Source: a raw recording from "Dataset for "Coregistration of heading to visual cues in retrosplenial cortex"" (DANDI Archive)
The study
The authors image calcium activity in posterior dysgranular retrosplenial cortex of awake, head-fixed mice inside a round, air-floated chamber with visual cues on its wall. They ask how this cortex relates the sense of heading to visual landmarks, recording local excitatory neurons or incoming axons.

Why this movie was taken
It is one of many recordings, not chosen for what it shows. A motor turns the chamber, wall and floor, around a female mouse (SKKS089; TITL-GCaMP6s, Slc17a7-Cre). The star-and-bar wall pattern repeats every 180 degrees; cue positions are not recorded. This is the first rotation block, lit according to the protocol. One grayscale two-photon panel shows GCaMP6s in excitatory neurons, brighter when calcium rises with firing. The clip has 150 frames, 0 to 59.6 s, about 0.4 s apart, each averaging four raw frames; timing assumes 10 frames/s, though the file states about 20. Heading starts at 168 degrees; full turns end at 9.3, 18.1, 27.4, 36.5, 45.4 and 54.3 s. Pixels are 1.36 µm (field about 650 µm, central crop). Sideways motion was corrected, focus shifts remain; smoothing is light and contrast fixed. Bleaching is uncorrected; the picture may be rotated or mirrored.

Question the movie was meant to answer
Does the activity of individual neurons vary with heading relative to the chamber, and if so, how does it compare across turns and across the two halves of the repeating wall pattern?

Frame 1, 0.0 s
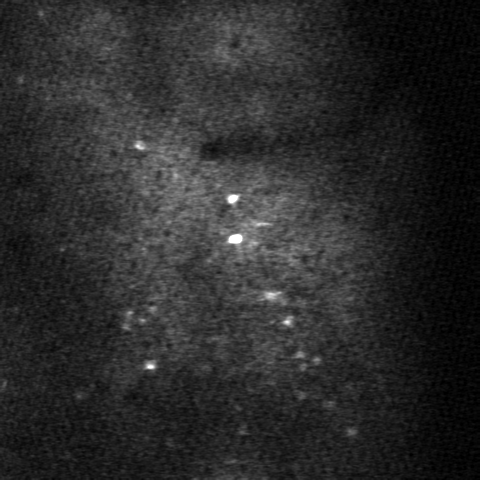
Excitatory neurons of the posterior dysgranular retrosplenial cortex are being filmed in an awake mouse. In other work, this cortex receives visual input as well as heading signals from the anterior thalamus and neighbouring areas, and it is thought to tie the internal sense of direction to landmarks. Each spike train opens voltage-gated calcium channels, and GCaMP6s brightens as it binds the calcium. The sensor decays over a second or so, so a brief burst should outlast several frames. The chamber turns around a fixed head, so visual flow changes while vestibular input from head rotation is absent. Because the wall pattern repeats every 180 degrees, a purely visual cell should fire twice per turn, whereas a cell using a heading estimate could favour one half.

At 168 degrees, activity looks sparse. Two soma-sized cells in the middle of the field far outshine the rest, a handful are moderately bright, and most are lost in the diffuse glow, probably neuropil and out-of-focus cells. The dark band above the bright pair is probably a blood vessel's shadow. The two brightest cells may be firing, or may simply carry high resting calcium or much sensor; one frame cannot separate these, nor show any tuning.

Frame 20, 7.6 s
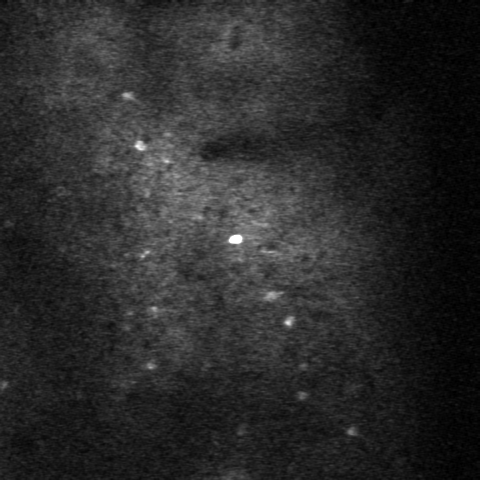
The population is swapping its active members as the chamber covers about four-fifths of its first turn. The upper of the two brightest neurons had evidently been firing: its GCaMP6s signal falls steeply by 2.4 s, is nearly lost by 4 s and has not returned. Calcium was probably being cleared after a burst, since its neighbour stays bright and in place, which argues against a focus shift. That neighbour clips the display throughout, so it could be firing steadily or overfilled with sensor, and any modulation is hidden.

Other cells follow their own timing. One toward the top brightens from about 2.4 s and persists. A cell left of the vessel shadow and another below the bright pair dim, then recover by 6.4 to 7.6 s.

The upper bright neuron shows no second peak near the half-turn, about 4.6 s, as a purely visual cell should. That hints at one-sided tuning, but an arousal- or movement-driven burst would look the same until later turns.

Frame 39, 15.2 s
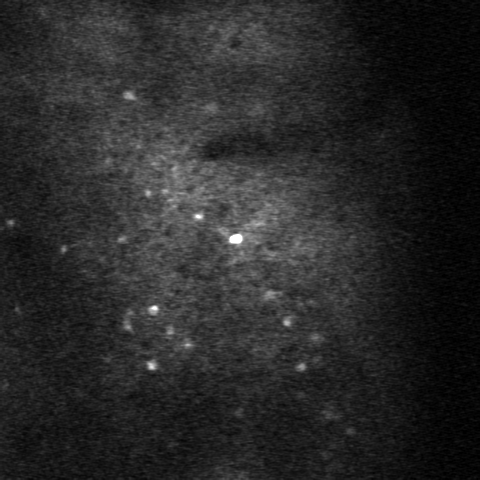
The active ensemble keeps turning over as the chamber passes the full turn and the second half-turn, and some cells may be repeating. The neuron left of the vessel shadow stays bright to 8.8 s, dims from 9.2 s and is down to about a third by 12.8 s, while a second soma to its lower right glows only weakly around 9 to 10 s. The first cell has no second peak opposite its 7.6 to 8.8 s firing, as expected of a cell preferring one half, though one bout cannot establish tuning. The cell below the bright neuron dims more slowly and partly recovers by 15.2 s.

Others take over: the lowermost left neuron strengthens from about 8.8 s, and another just above it switches on at 10.8 s and peaks near 14 s, around the half-turn. A cell up and left of the clipped neuron also switches on at 10.8 s, dips and rises again. These opposing changes, with the clipped neuron unchanged in size, argue for separate firing rather than a focus shift, including in the cells newly visible at 15.2 s.

The upper bright neuron stays dark when its initial heading returns at 9.3 s, weakening my earlier hint of one-sided tuning.

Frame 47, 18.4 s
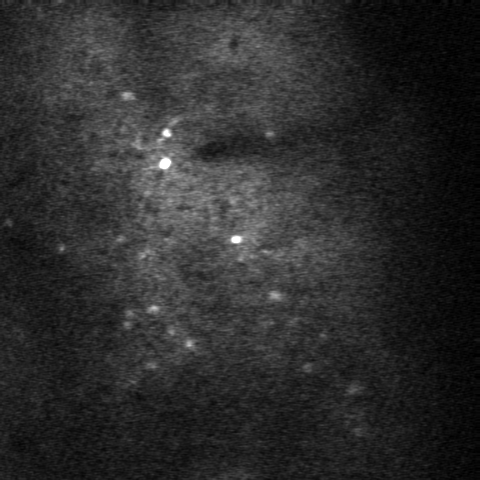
Two neurons just left of the vessel shadow become strongly active as the chamber completes its second turn at 18.1 s, probably because spiking has loaded them with calcium. The lower one emerges at 17.2 s and saturates by 17.6 s, while the upper one follows about 0.8 s later, its attached dendrite-like process also bright by 18.4 s. The lower cell starts before the clipped neuron or the rest of the field changes, so it is probably firing rather than drifting into focus.

Neither is the neuron that fired from 7.6 to 8.8 s, which lies about 40 µm farther out and is still weak. The lower cell glowed faintly around the end of the first turn and was silent around the half-turn at 13.7 s, so its return near 330 degrees fits a preference for one half of the repeating pattern, although the first rise was slight.

The lowermost left cell fades after 17.2 s, as does the small cell up and left of the clipped neuron, slightly earlier. The clipped neuron itself shrinks to about half its usual extent at 18.4 s, so a focus shift may add to the late dimming and to the upper cell's brightening.

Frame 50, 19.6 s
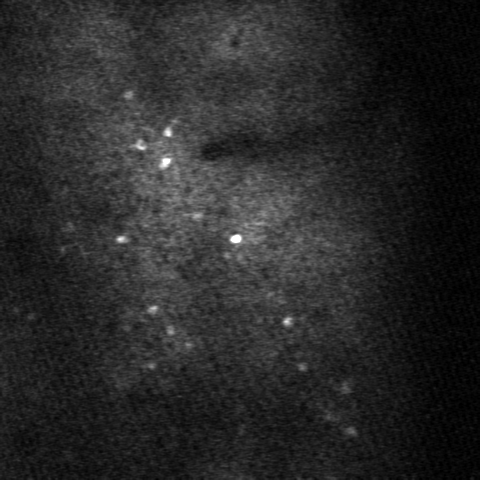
Activity is passing among neighbouring neurons as the chamber moves about 60 degrees into its third turn. A third cell left of the vessel shadow joins the active pair: it emerges at 18.8 s, peaks near 19.2 s, then shows a bright rim around a darker centre, consistent with GCaMP6s being excluded from the nucleus. The lower cell of the pair begins to shrink from 19.2 s, while the upper one has only just begun to dim. A neuron farther down on the left brightens steadily to 19.6 s, which looks like sustained firing.

Focus drift is probably mixed in. The clipped neuron stays smaller than before 18 s; the cell below it dims within 0.4 to 0.8 s while another just beyond it goes from lost to bright in one 0.4 s step at 19.2 s, a swap that suggests a slightly different plane.

The third cell is probably the one that fired from 7.6 to 8.8 s, about 300 to 345 degrees into the first turn. Its new peak near 50 degrees comes some 70 degrees later and it did not fire there a turn earlier, so one-sided tuning remains unproven.

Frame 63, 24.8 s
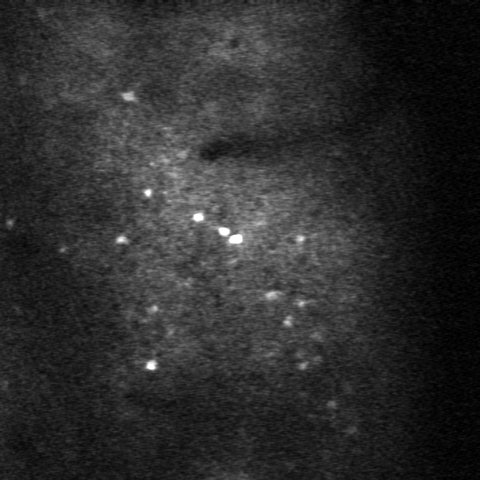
The active ensemble is handing over again as the chamber passes its third half-turn, near 22.9 s. The trio left of the vessel shadow fades from 19.6 s and is almost lost by 22.4 s, a pace consistent with calcium clearance after spiking slows. None of the three peaks again in the opposite half by 24.8 s, which speaks against simple twice-per-turn visual responses in these cells.

The lowermost left neuron brightens by 21.2 s and stays active. It is not the cell just above it that peaked near 14 s, and it was itself active from about 9 to 17 s, across both halves of the second turn, so it gives no clear sign of heading tuning.

A neuron up and left of the clipped cell rises from 21.6 s, and another farther along the same line by 23.2 s, when the clipped neuron also regains its usual extent. A third, beside the clipped cell, goes from undetectable at 24.0 s to bright at 24.4 s and saturating at 24.8 s, probably through a burst. It starts before several cells and the background jump together at 24.8 s, so a focus shift or shared arousal may exaggerate its peak but is less likely to cause its onset.

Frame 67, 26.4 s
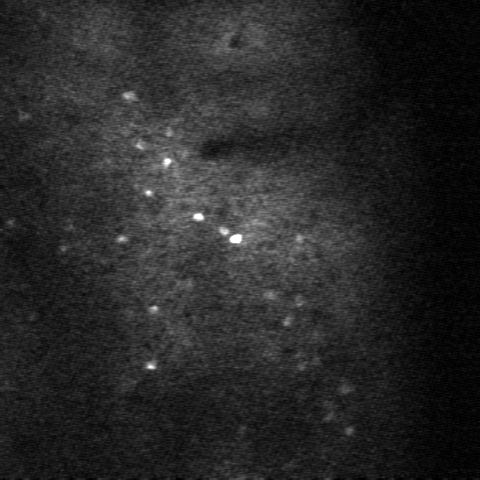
Neurons left of the vessel shadow are becoming active again as the chamber moves through the last third of its third turn. One goes from undetectable to bright within 0.4 s at 25.2 s and stays bright; it is probably the lower cell that saturated near 17.6 s, now starting about 60 degrees earlier in the turn. Another rises beyond its upper left in step, showing a GCaMP6s rim around a darker centre at 25.6 s, as expected of sensor kept out of the nucleus. If this rimmed cell is the one that fired from 7.6 to 8.8 s, it has returned at nearly the same heading, restoring some support for preference for one half. However, faint lower-right cells also become clearer at 25.2 s, so a focus shift may sharpen the onsets.

The neuron beside the clipped cell stays saturated to 25.6 s, then fades modestly over the next 0.8 s while its neighbour stays clipped. Its rise and decline fit a burst followed by partial calcium clearance. The lowermost left neuron also dims, later than the half-turn. Lower-right cells and the diffuse background weaken together, suggesting a shared drop in activity or a slight focus change.

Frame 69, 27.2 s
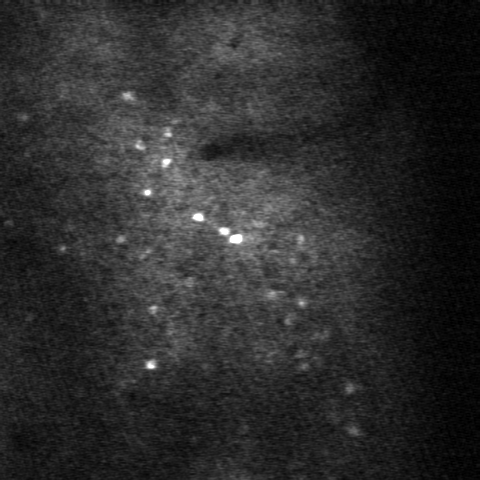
The neuron beside the clipped cell is probably sustaining one long bout as the chamber nears the end of its third turn. Its GCaMP6s signal had sagged by about a quarter at 26.4 s, recovers partly at 26.8 s and saturates again by 27.2 s, without ever approaching its silent level in between. Its two peaks, about 100 degrees of rotation apart, therefore look like one broad bout from roughly 240 degrees to the turn boundary with renewed spiking near the end, rather than two responses half a turn apart.

The group left of the vessel shadow remains active, and an upper member brightens at 27.2 s. If these include the cells active around 18 s, that is a second bout near the end of a turn. Another neuron, between this group and the lower-left cells, brightens by 26.8 s and holds.

The lowermost left neuron also recovers at 27.2 s, within this late part of the turn, so it still shows no half-turn preference. Because several cells and the background rise together in this last frame, shared arousal or a slight focus shift may contribute.

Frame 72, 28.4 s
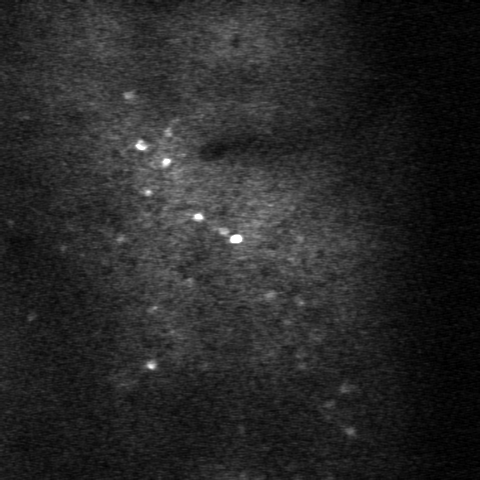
The neurons left of the vessel shadow appear to be repeating a firing sequence as the chamber completes its third turn and moves about 40 degrees into the fourth. The upper cell with the dendrite-like process peaks near 27.6 s, then dims, while the cell to its left climbs from weak at 27.2 s to saturation by 28.0 s and stays bright with a partial rim. If these are the same cells as in the previous trio, both peak within about 20 degrees of their previous phase and in the same order. Their quiet near the intervening half-turn makes this the best evidence so far for preference for one half of the pattern, although two turns remain few.

The lower cell stays bright but started earlier this time, so its timing is looser. The neuron beside the clipped cell fades steadily, as expected of calcium clearance. Slight background dimming and vessel changes may exaggerate the losses, but one cell's rise against them suggests real firing.

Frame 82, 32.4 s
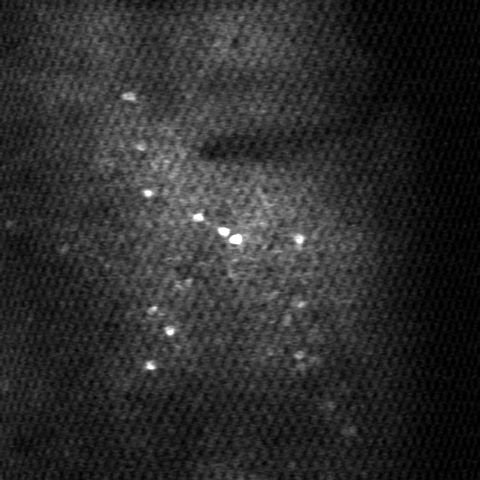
Activity has again left the neurons beside the vessel shadow and moved to other cells as the chamber passes its fourth half-turn, near 32 s. The trio fades from 28.4 s and is nearly lost by 31.6 s, a pace that fits calcium clearance after firing slows. Only the leftmost is still faintly visible at 32.4 s, so no second peak has appeared near this half-turn, extending the evidence for preference for one half of the pattern.

Meanwhile a lower-left neuron emerges at 29.2 s, is bright by 30.0 s and holds, probably through sustained firing. The lowermost left neuron beneath it stays active, so it shows no clear half-turn preference. The two neurons strung up and left of the clipped cell likewise stay bright through this whole half of the turn as they did through the last, which argues against simple heading tuning in them.

The neuron beside the clipped cell brightens at 32.0 s and saturates by 32.4 s, as a cell to its right switches on. It is active near 200 degrees here and was active from about 240 to 350 degrees a turn earlier, which argues against narrow tuning but allows a broad one-sided preference. The background also jumps at 32.4 s, so arousal or focus may contribute.

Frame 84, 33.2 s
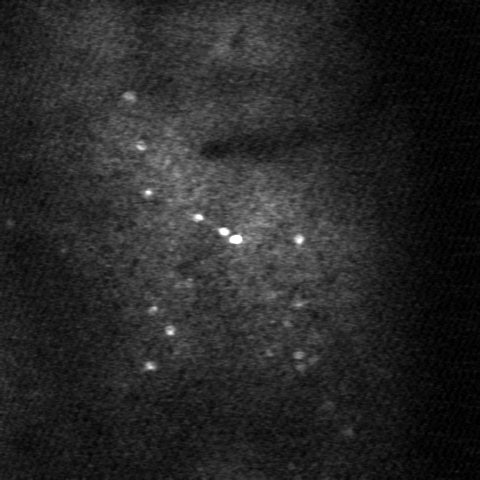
The same neurons stay active as the chamber turns from about 200 to 230 degrees into its fourth turn, with no clear handover. The neuron beside the clipped cell remains saturated at 33.2 s, so its bout lasts at least 0.8 s. The cell to its right also stays bright, although slow GCaMP6s decay means neither needs to be spiking throughout.

The leftmost neuron beside the vessel shadow becomes slightly clearer, with a partial rim, while several other cells dim. That opposite change could be weak renewed firing, but it is small and a slight focus shift could also expose the rim. It is no convincing opposite-half response, and its former partners remain quiet.

The background settles back within 0.8 s of its jump at 32.4 s, together with the lower-left pair, so that rise was brief. A regular interference-like texture fades over the same frames, but it had been strong for more than a second before the background rose, so it probably did not cause the jump; arousal or a brief focus shift remains the better explanation.

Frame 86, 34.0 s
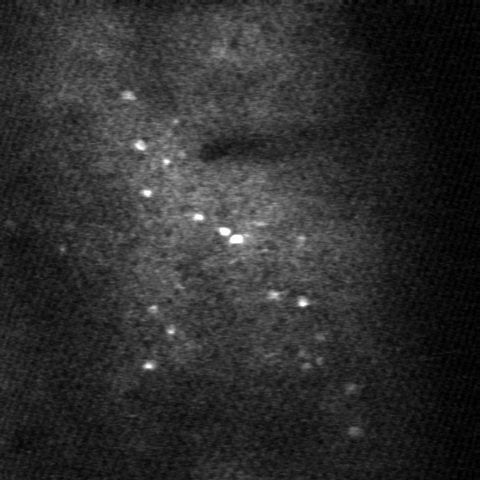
Neurons left of the vessel shadow are probably starting another bout as the chamber passes about 260 degrees into its fourth turn. At 34.0 s the leftmost cell brightens, and a soma to its lower right goes from undetectable to bright within 0.4 s. If this soma is the one that switched on at 25.2 s, its onsets fall within about 15 degrees on successive turns, after silence around the intervening half-turn. That strengthens the case for preference for one half of the pattern.

However, the cell to the right of the clipped neuron falls from bright to barely visible within 0.8 s, fast for GCaMP6s decay, while several lower-right cells emerge or change outline. A focus shift probably contributes, and similar lower-right changes accompanied the 25.2 s onset. Tissue movement locked to rotation could therefore mimic tuning. Against this, the neuron beside the clipped cell and the lowermost left neuron stay bright, so any shift is uneven across the field.

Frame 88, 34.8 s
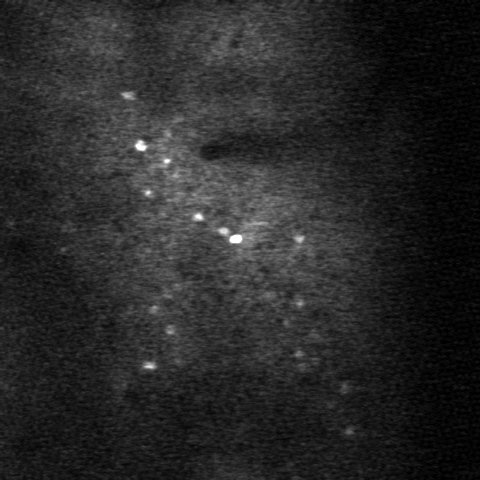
The neurons left of the vessel shadow are sustaining their bout as the chamber moves from about 260 to 300 degrees into its fourth turn. The leftmost cell saturates by 34.4 s and stays bright against the slightly dimmer field, which favours real spiking over a focus shift. If it is the cell that saturated at 28.0 s, it reaches its peak about 100 degrees earlier in the turn, although it was already moderately bright at this phase one turn before. The onset of the bout therefore repeats better than its peak, so a precise firing sequence looks less likely than a broad preference for one half. Its lower-right neighbour stays bright, but the cell farther down fades.

The neuron beside the clipped cell stays saturated until 34.4 s, then falls by 34.8 s. It was also active and then fading near this phase one turn earlier, consistent with broad one-sided tuning.

The cell to the right of the clipped neuron, nearly lost at 34.0 s, is bright again at 34.4 s, while a lower-right cell that had appeared then nearly vanishes. A brief focus shift probably produced both. The vessel group stays bright after it passes, so that shift does not explain its onset.

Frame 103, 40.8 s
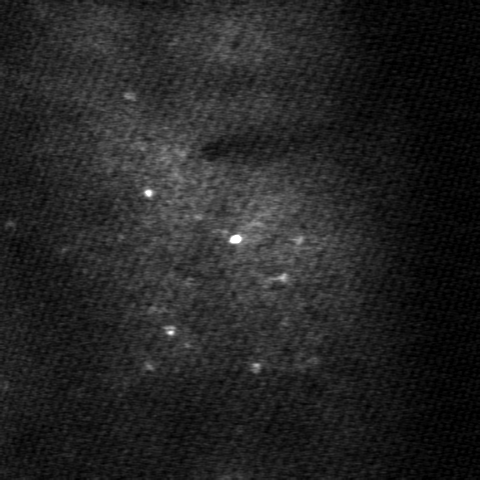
The ensemble is handing over again as the chamber completes its fourth turn and nears the next half-turn. The leftmost neuron beside the vessel shadow loses GCaMP6s signal from 34.8 to 36.8 s, consistent with calcium clearance, and its lower-right neighbour declines with it. A different soma, nearer the end of the vessel shadow, appears weakly by 36.0 s, is clearest at 36.8 s, about 15 degrees past the turn boundary, then fades. The upper cell with the dendrite-like process does not rise here, so its peak near the boundary, seen in the two previous turns, fails to repeat. The trio is nearly quiet by 40.8 s, adding support for preference for one half in its leftmost and lower members.

The neuron right of the clipped cell brightens at 36.8 s, about half a turn after it appeared at 32.4 s; that could reflect a twice-per-turn visual response, or focus.

By 40.0 s the lower-left neuron above the lowermost one fires strongly, somewhat later in the turn than its previous bout. A cell with an attached process appears to the lower right then too, so focus drift may contribute.

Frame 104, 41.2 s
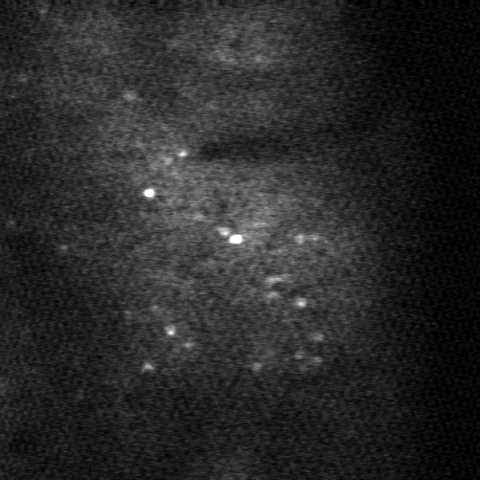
Several neurons brighten almost together as the chamber passes its fifth half-turn, probably through a mix of new firing and a focus shift. The neuron beside the clipped cell goes from barely visible to bright within 0.4 s, about 190 degrees into the turn. One turn earlier it switched on at about 185 degrees, so this is a close repeat on successive turns and supports a broad heading preference, although its third-turn onset, near 235 degrees, was later.

A cell at the left end of the vessel shadow also appears, with a weaker neighbour. It is probably the soma that peaked at 36.8 s, just past the turn boundary, and not a member of the trio. It has therefore been active at two headings about half a turn apart, as a cell driven by the repeating pattern would be, though one pair of bouts is little evidence. The trio itself stays quiet.

However, several lower-right cells emerge simultaneously, while the cell with the attached process loses its bright end and changes outline within 0.4 s, so new tissue probably entered focus. The background rises and the neuron farther down on the left also strengthens, so shared arousal remains possible.

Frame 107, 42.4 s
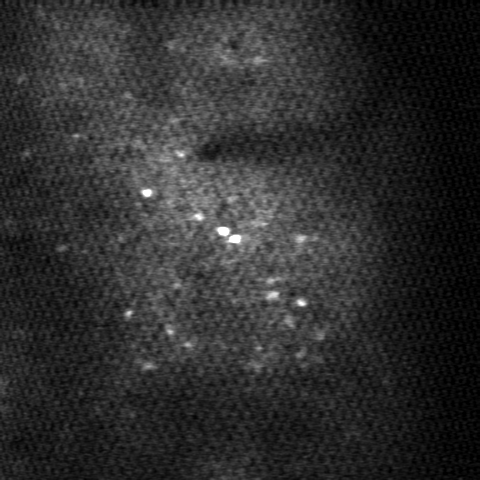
The neuron beside the clipped cell has gone into a sustained bout as the chamber turns from about 190 to 240 degrees of its fifth turn. Its GCaMP6s signal saturates by 41.6 s, near 205 degrees, and holds to 42.4 s. One turn earlier it first saturated near 200 degrees, so the timing now repeats closely, strengthening the case for a broad one-sided heading preference. Its third-turn onset, near 235 degrees, was later. The clipped neighbour keeps its place, which argues against a large focus shift there.

Elsewhere activity is probably changing hands. The lower-left neuron above the lowermost one fades from 42.0 s while a cell to its upper left emerges, and lower-right neurons brighten by 42.0 s, one of them in step with the neuron beside the clipped cell, as on earlier turns. These changes accompany a raised background, so focus drift or arousal may contribute.

The soma at the vessel's left end holds to 42.0 s, then begins to weaken, a smaller but similar bout to the one it had half a turn earlier. The trio beside it remains silent in this half.

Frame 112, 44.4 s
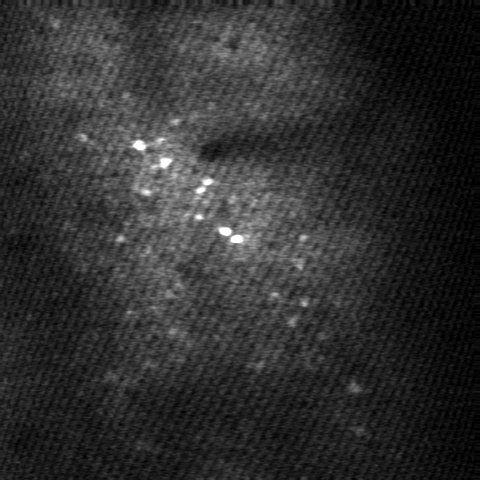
The neurons left of the vessel shadow are entering another bout as the chamber turns from about 240 to 320 degrees of its fifth turn. The weak soma at the vessel's left end fades away by 43.6 to 44.0 s. The lower cell of the trio then lights up at 44.0 s, near 305 degrees, and the leftmost cell to its upper left rises from faint to saturating by 44.4 s. The lower cell's earlier bouts began near 330, 270 and 270 degrees in successive turns, so if it is the same neuron, it repeatedly favours the last third of a turn. This supports a broad preference for one half of the pattern, although onset varies by tens of degrees.

Between this group and the clipped cell, one neuron brightens from 42.8 s and a close neighbour joins at 44.4 s. The neuron beside the clipped cell stays saturated, outlasting its previous bout, which fell by 300 degrees.

Lower-right cells emerge by 43.6 s while others fade, and the field as a whole is unusually bright, so focus drift or arousal probably contributes, but the steady clipped pair argues against a large shift there.

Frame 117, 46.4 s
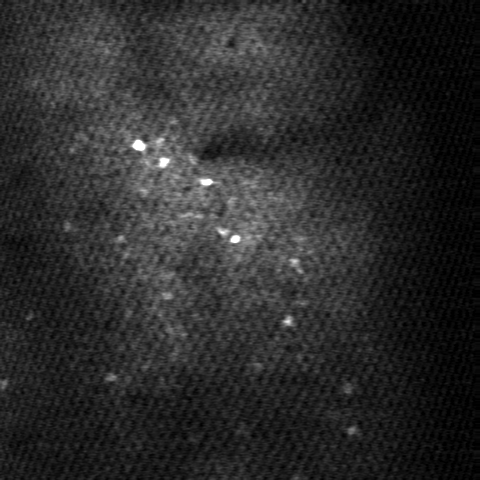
Neurons left of the vessel shadow keep firing, or at least keep calcium high, as the chamber completes its fifth turn at 45.4 s and moves about 40 degrees into the sixth. The leftmost cell stays saturated and its lower-right neighbour stays bright. A soma between and above them, not seen in earlier bouts, strengthens at 45.6 to 46.0 s, roughly 10 to 30 degrees into the turn, then fades. The cell with the dendrite-like process lies farther to the right and stays dark, so its early peaks at the turn boundary again fail to return.

Below this group, toward the clipped cell, one neuron saturates by 45.2 s and swells in brightness to 46.0 s, probably a burst, while its close neighbour fades.

The neuron beside the clipped cell dims from 46.0 s, a pace that fits calcium clearance. Its bout spanned roughly 190 degrees to just past the turn boundary, supporting a broad preference for one half. However, the clipped cell shrinks to about half its extent at 45.6 s, as it did near 18.4 s, and the small cell up and left of it is lost within 0.4 s. A focus shift may exaggerate the fade, though the vessel group holds through it.

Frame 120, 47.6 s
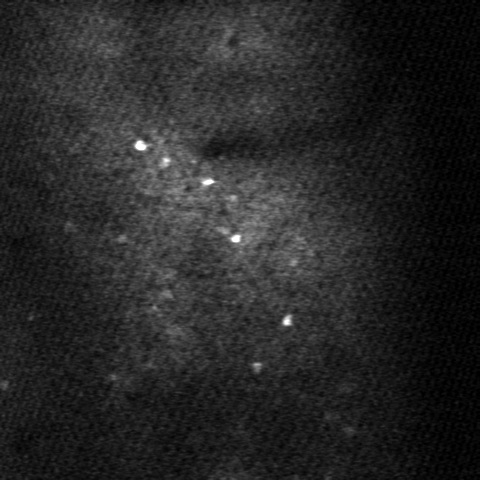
Neurons left of the vessel shadow are leaving their bout at different rates as the chamber turns from about 40 to 95 degrees into its sixth turn. The leftmost cell's lower-right neighbour dims steadily to about two-thirds by 47.6 s, and the upper soma is nearly lost by 47.2 s, a pace that fits calcium clearance after spiking slows. The leftmost cell stays saturated, and so nearly does the neuron below the group, so both are probably still firing or carrying a large calcium load. One turn earlier the leftmost cell had fallen to about half by the turn boundary, so its offset now comes at least 80 degrees later. Its tuning, if any, is broad and variable.

The neuron beside the clipped cell falls to a weak signal, as expected for a bout confined to the second half of the turn.

Toward the lower right, one cell brightens and another below it emerges gradually, yet two farther cells and a faint soma beyond the lower-left group fade. The lowermost left neuron is now dark. These opposing changes could be a change of active cells, but the clipped cell remains small, so focus drift may contribute.

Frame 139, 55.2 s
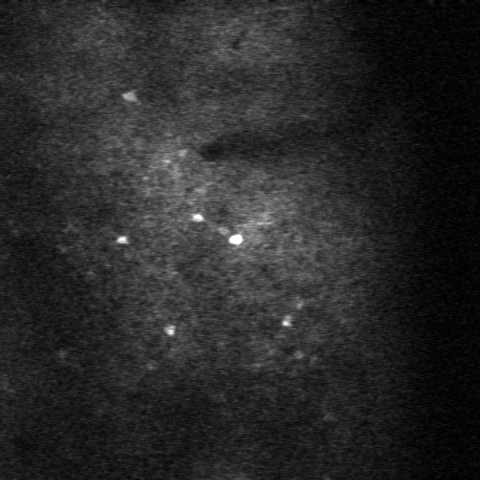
The neurons left of the vessel shadow break their pattern as the chamber finishes its sixth turn at 54.3 s and enters the seventh. The leftmost cell dims from 48 s and is nearly lost by 52.8 s, consistent with calcium clearance, but the group shows no clear bout near 300 or 350 degrees. At 55.2 s only weak signal remains there, which weakens my case for repeatable one-sided tuning. The neuron beside the clipped cell also skips this turn, showing no bout in its second half.

Other cells take over. A lower-left neuron emerges at 48.8 s and is bright by 50.0 s, near the half-turn; its last three onsets have come progressively later in the turn, but it now stays bright past the boundary. A soma up and left of the clipped cell appears by 50.0 s and stays bright too, while the neuron farther down on the left rises between 51.2 and 54.4 s. The upper bright neuron that faded in the first turn glows weakly again from about 47 to 51 s.

The clipped cell regains its earlier extent between 50 and 52.4 s, and the process beside it reappears. Both match earlier times when the trio was bright, so lost focus is a poor explanation for its missing bout.

